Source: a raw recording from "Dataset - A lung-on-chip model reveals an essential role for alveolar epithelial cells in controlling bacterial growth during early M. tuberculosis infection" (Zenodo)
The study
The authors infect a lung-on-chip model containing alveolar epithelial cells with M. tuberculosis and extract fluorescence intensity over time from image stacks to measure bacterial growth.

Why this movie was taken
It is one of many time-lapse fields collected for growth measurements, not chosen for what it shows. Strain, treatment, host species, infected cell type and time since infection are not recorded. Left: transmitted light, one z-plane (plane 14 of 14 in frames 1-3, plane 11 in frames 4-8); small fixed rings are probably chip membrane pores. Right: maximum projection of 14 planes 5 µm apart; green is inferred to be fluorescent bacteria (single rods unresolved, halo is out-of-focus light), magenta is an unidentified second fluorescence channel. 0.216 µm per pixel. Eight frames, inferred 4.5 h apart: frames 1-3 span 9 h, then a gap of unknown length, then frames 4-8 span 18 h. Focus, position and brightness may jump between frames 3 and 4. In frames 1-3 the green object lies at the stack's end and may look too dim or blurred; frame 3 has a raised green background. Contrast is fixed over time.

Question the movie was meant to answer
Does the bacterial fluorescence at this site change over time, and if so, how?

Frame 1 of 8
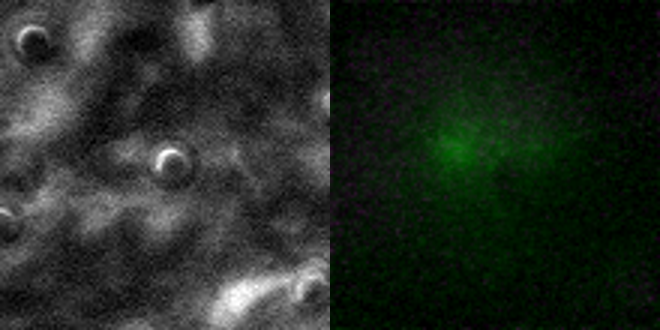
A small group of *M. tuberculosis* probably sits in or on the cell layer of this lung-on-chip, where alveolar epithelial cells line a porous membrane. In the living alveolus, epithelial cells form a thin gas-exchange barrier and type II cells secrete surfactant, while macrophages patrol the surface and engulf inhaled bacilli. Inside a host cell, the bacterium can block phagosome maturation and replicate, or be restrained or killed. It divides slowly: bulk doubling times are usually 18-24 h, though single-cell imaging in macrophages finds everything from no growth to doublings in under 16 h (PMC13522540). Even unrestricted growth would therefore give only a modest rise between images 4.5 h apart. If each bacterium makes a fairly constant amount of fluorescent protein, total signal tracks bacterial mass, although dead cells can stay fluorescent for a while and expression can shift.

At this first time point the bacteria give one weak, diffuse focus beside a membrane pore, with a fainter extension that could be a second group or scattered light. The focus lies at the end of the stack, so its dimness cannot be read as a low bacterial number. The second fluorescent marker gives only a very weak, broad haze that covers the bacteria and much of the layer beside them, strongest between the focus and its extension. It could come from a dimly labelled or autofluorescent cell, but it has no cell outline. Host cells otherwise appear only as mottled texture, so whether the bacteria are intracellular, and in which cell type, remains open.

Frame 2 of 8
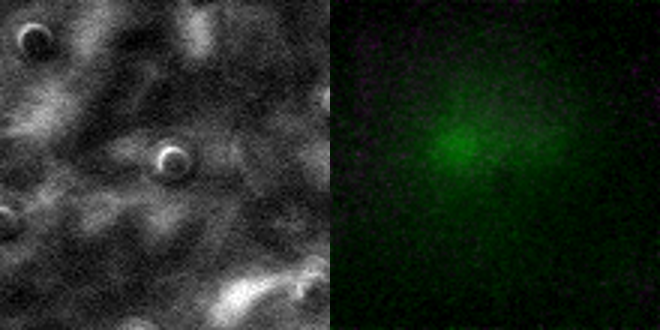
The bacteria have stayed put over about 4.5 h, so they are probably held inside or against something stationary rather than drifting in fluid. The main focus remains beside the same pore and looks slightly fuller and brighter. *M. tuberculosis* doubling about once a day would add only some 15% in this time, so the change is compatible with slow growth. A small focus shift at the end of the stack could produce the same change, so this is not yet evidence of replication.

The fainter extension persists in the same place, which makes random noise unlikely and slightly favours a second small group, though scattered light remains possible. The surrounding mottled texture also barely changes, giving no sign of host-cell rounding, detachment or large-scale migration. A resting epithelial cell would fit such a fixed site, but so would a settled macrophage, and the second marker still outlines no cell.

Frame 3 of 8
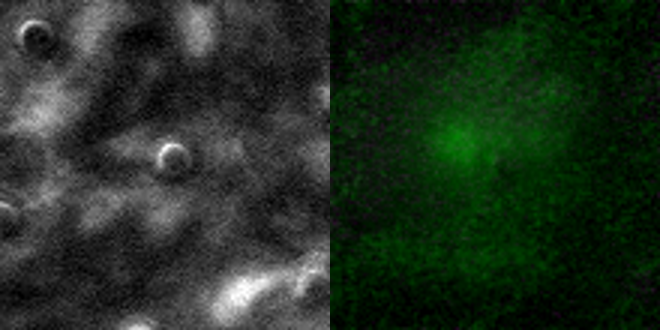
The bacterial focus holds its place beside the same pore. Its core is about a tenth brighter than 4.5 h earlier, but it stands only about 4% further above its surroundings, so this interval gives no convincing sign of growth. Over the 9 h so far the core has gained roughly a fifth, near what doubling once a day would add (about 30%), yet the raised background and the position at the stack's end make that figure unreliable. Slow replication, arrest and a balance of division and killing all remain possible.

The broad, patchy haze now around the focus is unlikely to be bacterial spread: *M. tuberculosis* lacks flagella and divides too slowly to fill tens of micrometres in one interval. The signal also rises in every corner of the field, far from the bacteria, which fits a general rise in background rather than anything the bacteria or one host cell did. The fainter extension now merges into this haze, so my earlier lean toward a second group is no better supported.

The host layer keeps its texture, with no visible rounding or detachment that would suggest cell death. The second marker keeps its weak haze over the site, without a cell outline.

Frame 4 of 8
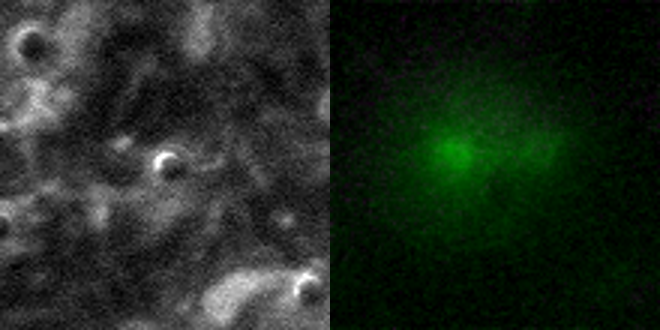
The bacteria have persisted at this site through the unrecorded gap, neither cleared nor carried away: the main focus keeps its place beside the pore once a shift of the whole field of less than 1 µm is allowed for. That favours bacilli held within a stationary cell or attached to the layer, though not which.

A fainter second focus now stands out about 17 µm away, where the earlier extension lay, so a second small group is the better reading. Because it was hinted at from the start, it is probably not newly spread from the first.

The broad haze has largely gone, supporting a temporary background rise over bacterial spread. Above that background, the main core is about 30% brighter than in the previous image and its edge is tighter. Bacterial growth across the gap could do this, but the focus no longer lies at the end of the stack, and better focus alone would brighten and tighten it too, so the gain cannot be assigned. A small bright body in transmitted light near the main focus could be a bacterial clump or a host vesicle, but the changed plane may simply have revealed it. The second marker's haze over the site is weaker than before and still outlines no cell.

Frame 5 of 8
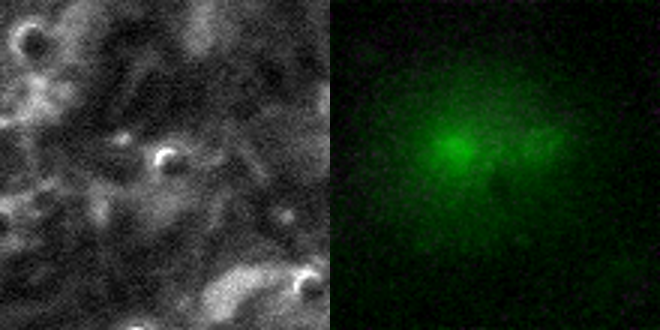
The bacteria are probably replicating: the main focus brightens by about 25% in about 4.5 h and its halo rises by the same fraction. This comparison is safer than the early ones because the signal no longer sits at the stack's end. Doubling once a day would give about 15%, so the gain is somewhat larger than that pace predicts. The focus became slightly broader rather than sharper, which argues against refocusing as the cause, but one interval cannot separate more bacteria from more fluorescent protein in each. The second group also brightens, by about a quarter above the halo it sits in, about 18 µm away. The two groups keep their spacing, so neither is being carried by a migrating cell independently of the other.

The small bright body beside the main focus persists in the same plane, so it is a stable structure. A similar body lies farther off without matching bacterial fluorescence, so such bodies need not be bacterial clumps; a host vesicle or cell debris is at least as likely. The host layer, moving only with a slight whole-field shift, shows no rounding or detachment. The second marker's weak patch between the two bacterial groups persists without a cell outline.

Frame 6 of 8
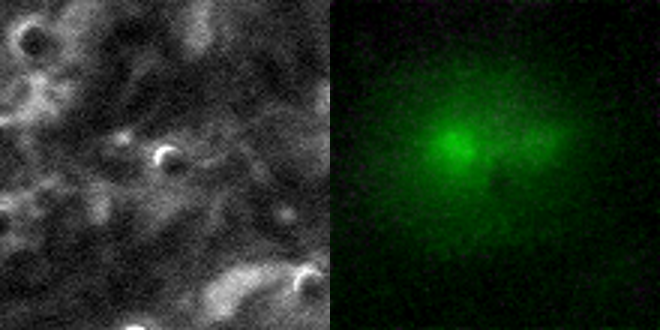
The bacteria in the main group are probably still accumulating. Their focus brightens by a further 21% over about 4.5 h, and its halo strengthens in step. The gain since imaging resumed is about 50% in 9 h, more than the 30% that doubling once a day predicts; if signal follows bacterial mass, the group is doubling in roughly 15 h. That is fast for bulk *M. tuberculosis* but within the range seen for single microcolonies in macrophage cultures (PMC9600446). The field's empty edges keep the same low signal and the focus has not sharpened, so brighter illumination or refocusing is an unlikely cause. More fluorescent protein per bacterium could still contribute.

The second group sits within the first group's halo, but it brightens by about a fifth even above that halo, so spillover alone does not explain it. Both groups keep their positions, so the gain looks like local build-up without visible spread to new sites. The host layer shows no rounding or detachment, so any replication so far comes without obvious host-cell death. The second marker gives only a weak patch between the groups, leaving the niche unknown.

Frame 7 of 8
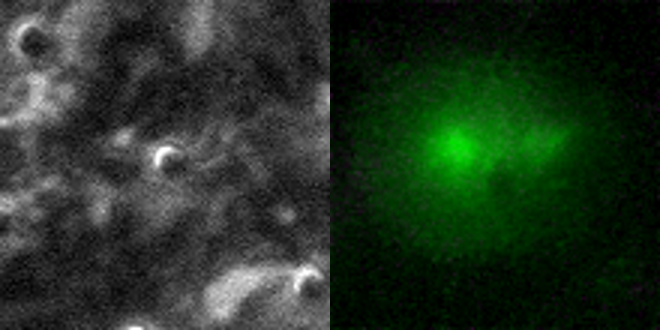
The bacteria in the main group are most likely still multiplying: their focus and its halo brighten for a third interval in a row, the core by about 28%. Over the 13.5 h since imaging resumed the core has nearly doubled, whereas doubling once a day would predict nearly 50% more. If signal follows bacterial mass, one doubling has taken about 14 h. The empty edges of the field stay as dim as before and the focus widens slightly instead of sharpening, which again argues against brighter illumination or a focus change. More fluorescent protein per bacterium could still add to it.

The second group now stands out better from the first group's halo, as an elongated patch with a clearer outer edge. Above that halo it has also nearly doubled since imaging resumed, so it is probably growing at a similar pace. Its outer edge lies close to the edge of the weak second-marker patch, which extends between the two groups; this might mark a host-cell border, but no cell outline confirms it.

Both groups stay in place, and the host layer shows no rounding or detachment, so any growth remains local and without visible host-cell death.

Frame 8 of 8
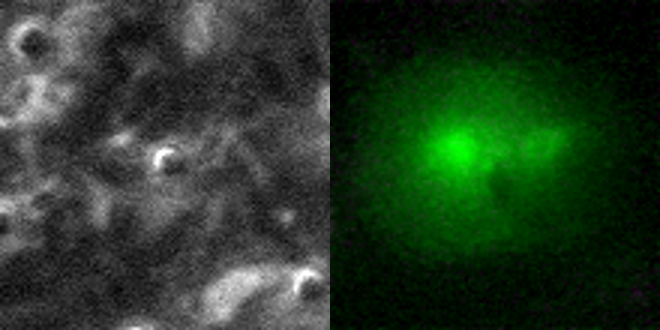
The bacteria in the main group most likely continue to multiply: their core brightens for a fourth interval in a row, by about 24%. Each step since imaging resumed has added a similar fraction (21-28%), which is what steady exponential growth should look like, so the absolute gain is now the largest. Over those 18 h the core has risen about 2.4-fold, where doubling once a day would predict about 1.7-fold. If signal follows bacterial mass, the doubling time is roughly 14 h, or 12-17 h depending on how the halo is treated. In macrophage cultures, growth this fast was seen in some intracellular microcolonies and was typical of bacteria growing on dead-cell debris (PMC9600446), so the rate does not identify the niche. More fluorescent protein per bacterium could contribute.

The second group brightens as well and keeps its place, with a broader, uneven patch that may be several bacilli or small clumps. Above the first group's halo it has risen about 2.2-fold in the same 18 h, so both groups grow at a similar pace. A short spur of the main group beside the pore also brightens, but it was already present, so it shows no new spread.

The host layer shows no rounding or detachment. The second marker's patch over the site is now fainter than at any earlier time and still outlines no cell. The site therefore supports local growth after the gap, in an unidentified niche; the first 9 h remain inconclusive.

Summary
In this lung-on-chip, alveolar epithelial cells line a porous membrane and *M. tuberculosis* grows on or within that layer. Because the bacteria divide slowly and make their own fluorescent protein, total signal roughly follows bacterial mass, though dead bacteria can stay fluorescent and expression can change.

From 0 to 9 h, the bacteria formed one dim focus beside a pore, with a fainter extension. The core gained roughly a fifth, but its position at the stack's end, and the raised background at 9 h, make that unreliable. The bacteria were still at the site after a gap of unknown length, when the extension resolved into a second group about 17 µm away.

Over the next 18 h, the main group brightened by 21-28% at every 4.5 h step, about 2.4-fold in all, and the second group rose about 2.2-fold above the first group's halo, both without moving. This is most simply steady division in place. The host layer showed no detachment or obvious death near the bacteria. The second marker gave only a weak, fading haze over the site with no cell outline, so the host cell type and whether the bacteria are intracellular remain unknown.

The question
Largely answered for frames 4-8: bacterial fluorescence rises at every step over 18 h, by a similar fraction each time, as exponential growth would. Taken as bacterial mass, this is a doubling time of about 14 h (12-17 h depending on how the halo is treated), faster than once a day. Empty parts of the field stay equally dim and noisy, and the focus widens rather than sharpens, so brighter illumination or refocusing is unlikely. Three other sites from this dataset, in this field and another, rise about 2.3- to 2.9-fold over the same frames, so the rise is not peculiar to this niche; a shared rise in fluorescent protein per bacterium cannot be excluded. The rate comes from display intensities, so it is approximate. Single-microcolony studies report a median near 28 h inside macrophages, some at about 12.5 h or less, and about 13 h on dead-cell debris (PMC9600446). Frames 1-3 cannot settle growth or its absence, and the roughly 30% gain across the gap may be refocusing.

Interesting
1. The two groups keep a nearly fixed spacing and brighten at a similar pace. They may occupy two stationary cells, or two compartments of one spread cell. The fixed spacing is fairly certain; the explanation is a guess. A membrane label with confocal imaging and LAMP1 staining would separate these.

2. The second marker leaves a weak patch, roughly 25 µm across, between the two groups and reaching the outer edge of the second. It fades to about half over the movie while the bacterial signal rises, so it is not spillover from the bacteria. It could be a dimly labelled or autofluorescent host cell whose label is bleaching or being lost. Confidence is low; identifying the label, and an unlabelled chip, would test this.

3. A small bright body lies within about 3 µm of the main focus in frames 4-8, with no steady change in shape. It could be a bacterial clump, a lipid droplet or a surfactant-storing lamellar body. Confidence is low, since a similar body elsewhere lacks bacterial signal. Lipid dye and ABCA3 staining, or correlative electron microscopy, would test this.

